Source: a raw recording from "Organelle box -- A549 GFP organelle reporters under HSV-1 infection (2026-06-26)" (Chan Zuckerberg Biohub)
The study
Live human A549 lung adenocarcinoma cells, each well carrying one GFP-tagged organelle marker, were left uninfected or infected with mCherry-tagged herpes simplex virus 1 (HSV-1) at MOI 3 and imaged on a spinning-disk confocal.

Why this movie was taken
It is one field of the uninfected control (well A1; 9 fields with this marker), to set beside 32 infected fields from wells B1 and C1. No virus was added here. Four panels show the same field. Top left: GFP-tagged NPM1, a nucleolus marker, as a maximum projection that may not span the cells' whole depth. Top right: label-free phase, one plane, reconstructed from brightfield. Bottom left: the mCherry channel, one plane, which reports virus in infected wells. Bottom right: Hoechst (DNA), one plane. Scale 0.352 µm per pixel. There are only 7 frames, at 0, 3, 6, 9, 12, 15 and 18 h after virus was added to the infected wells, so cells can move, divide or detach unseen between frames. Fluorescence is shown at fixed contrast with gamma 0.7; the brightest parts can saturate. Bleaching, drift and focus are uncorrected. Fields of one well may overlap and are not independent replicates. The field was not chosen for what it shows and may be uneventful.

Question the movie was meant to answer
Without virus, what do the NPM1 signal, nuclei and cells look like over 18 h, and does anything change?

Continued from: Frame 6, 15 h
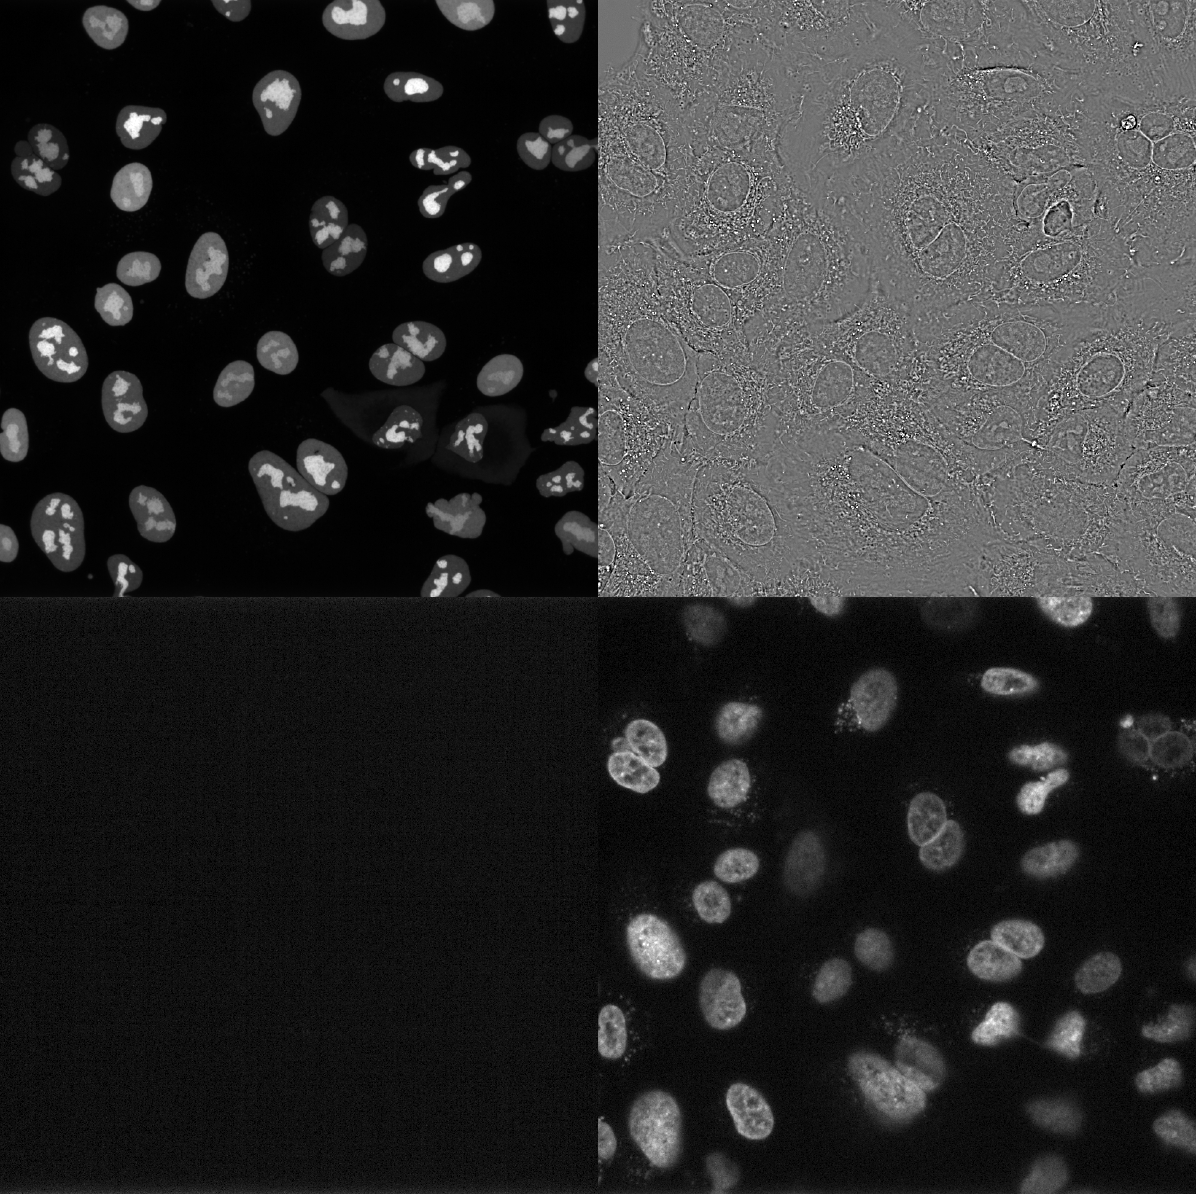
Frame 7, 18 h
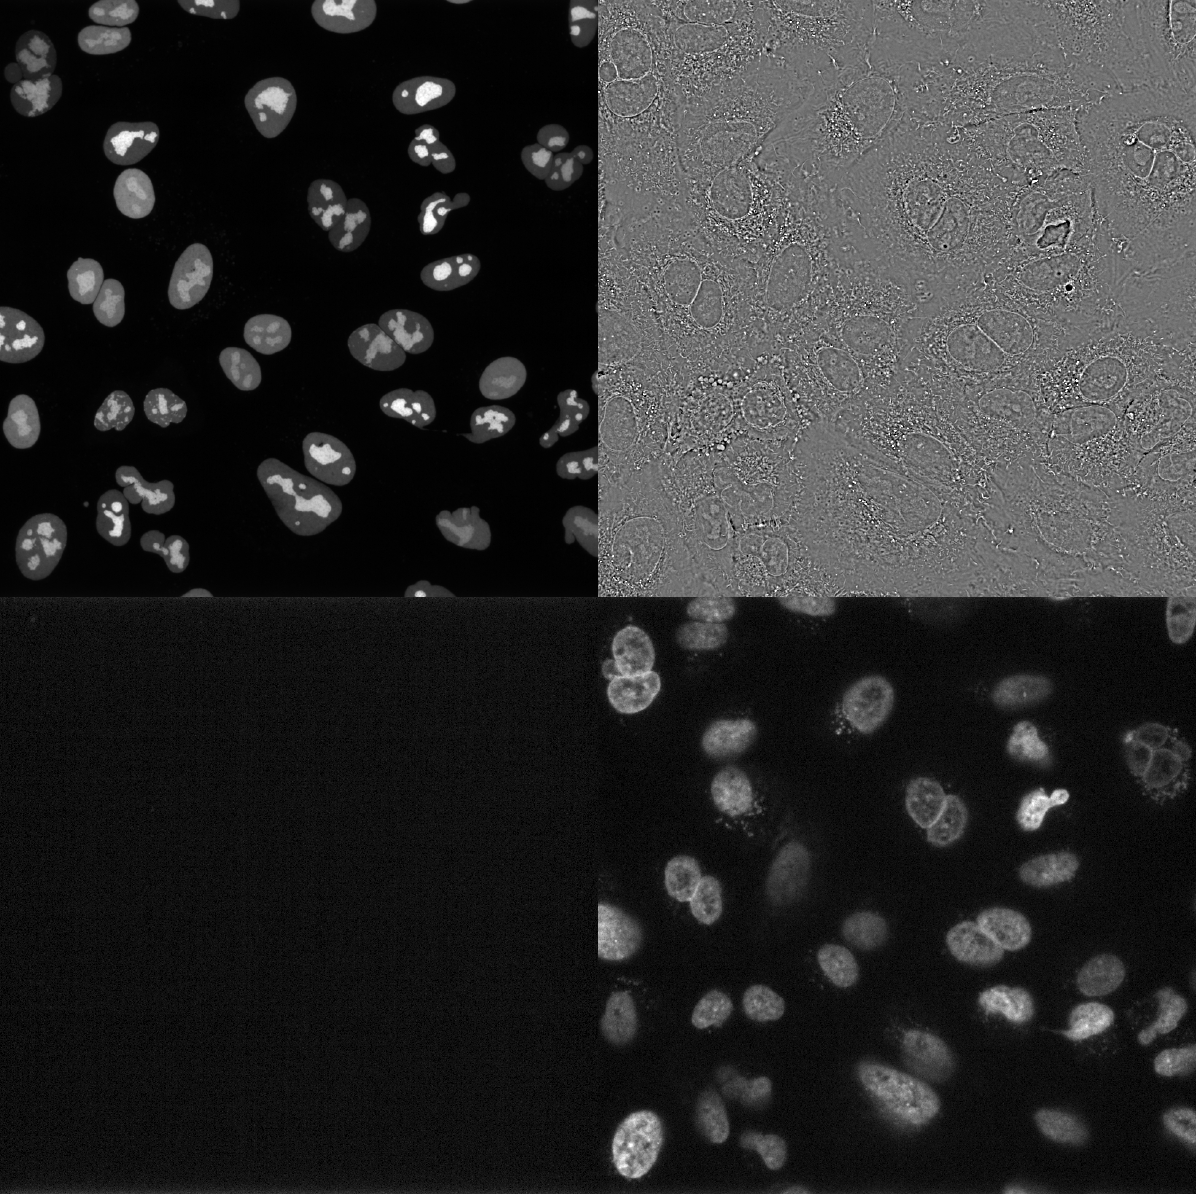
These uninfected cells are still dividing at 18 h, often leaving misshapen daughter nuclei. At lower left, the indented nucleus has probably become two small, separate nuclei holding many NPM1 fragments, with only a trace of NPM1 left in their cytoplasm, so import is nearly finished while nucleoli are still reassembling. Below them, another nucleus has probably given two lobulated ones. The neighbour carrying the micronucleus seems to have migrated beside them with it.

The chromatin-bridge daughters have moved from about 25 to 29 µm apart, yet both nuclei taper into tails that point at each other. A thin, beaded, NPM1-positive strand spans most of the gap and Hoechst follows much of it, so the bridge is stretched or only just broken. Their cytoplasmic NPM1 has cleared and their nucleoli have merged into larger bodies.

The distorted upper-right pair has also moved apart, favouring completed cytokinesis. The lobe seen at 15 h remains as a bud on a narrow neck, now with little nucleolar NPM1. At left, the two sister nuclei whose cells were joined at their tips at 6 h, and which lay apart from 9 to 15 h, now touch with no visible cell boundary between them. They may be pressed together or share a cell after late failure of abscission, so separation alone does not exclude a binucleate cell.

mCherry remains blank: nucleolar dispersal, fragmentation and nuclear distortion occur here without virus.

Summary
Uninfected A549 cells build ribosomes in their nucleoli, where NPM1 concentrates above an exchanging nucleoplasmic pool. Through 18 h, most interphase cells kept assembled nucleoli while migrating and filling open substrate, which was nearly gone by 15 h. Visible nuclei rose from about 30 to about 45, through division and probably immigration.

The main change came with mitosis. A mitotic cell at 0 h and rounded cells at 6 h had dispersed NPM1 and no clear nucleoli. An older likely pair at 6 h had cytoplasmic NPM1 and several small nucleoli; by 9 h, the marker had mostly returned to the nuclei and the nucleoli were fewer and larger. Nuclear import and nucleolar fusion probably explain these changes. Similar recovery followed likely divisions at 12 and 15 h, and a fresh pair at 18 h held many fragments. Some later daughters were misshapen, including two joined by a chromatin bridge at 15 h that were farther apart at 18 h but still trailed a thin, beaded strand. One lobulated nucleus leaked more NPM1 from 0 to 3 h and had stopped by 6 h, probably an envelope rupture that was repaired.

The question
The movie answers this clearly for one field and only partly for uninfected cells in general. Most interphase cells keep compact or lobed NPM1 nucleoli from 0 to 18 h, in nuclei that are mostly smooth, within a filling monolayer. Transient dispersal and fragmentation accompany likely divisions (0, 6, 12, 15 and 18 h), with recovery best shown by 6 to 9 h and 15 to 18 h. Touching, lobed and micronucleated nuclei and cytoplasmic NPM1 also occur, so none of these alone indicates HSV-1. mCherry shows no cellular signal in any frame. Two other fields of this well also keep their nucleoli, with median nucleolar contrast differing between fields (about 2 to 4). In two infected fields it falls from about 3.5 at 0 h to 1.2 at 18 h as mCherry rises, so lasting, field-wide loss of nucleolar NPM1 is what sets infection apart. The 3 h gaps hide most divisions and single planes miss some DNA.

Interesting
1. Likely sisters share an NPM1 pattern, and so do their likely mothers. The four daughters at 9 h keep nucleoli only about twice as bright as nucleoplasm through 18 h, like the bright-pool nuclei that preceded them, while the 12 and 15 h pairs come from high-contrast mothers and recover about fivefold or more. Total NPM1 is similar in both types, so inherited nucleolar state explains this better than expression level. Confidence is moderate, since lineages are inferred and bright nucleoli saturate. Test by tracking every few minutes, then measuring NPM1 exchange and rRNA synthesis.

2. Multinucleate-looking cells, including the central pair and the right-edge cluster, persist without visible division. Arrest after failed cytokinesis is possible, since A549 cells can stabilise p53 after it through the PIDDosome (PMC5287111). Persistence is clear; arrest is a guess. Test with membrane labelling, EdU and p21 staining, and p53 knockdown.

3. Irregular nuclear outlines become commoner late, and in two other fields of this well too, from about 6 to 12 h. Hoechst with repeated illumination might promote segregation errors, as light-exposed SiR-Hoechst does (PMC10509460), but abnormal nuclei existed at 0 h, crowding also raises the count, and lineages are few. Confidence is low. Compare unlabelled, unexposed and lower-dose wells, scoring bridges and γH2AX.

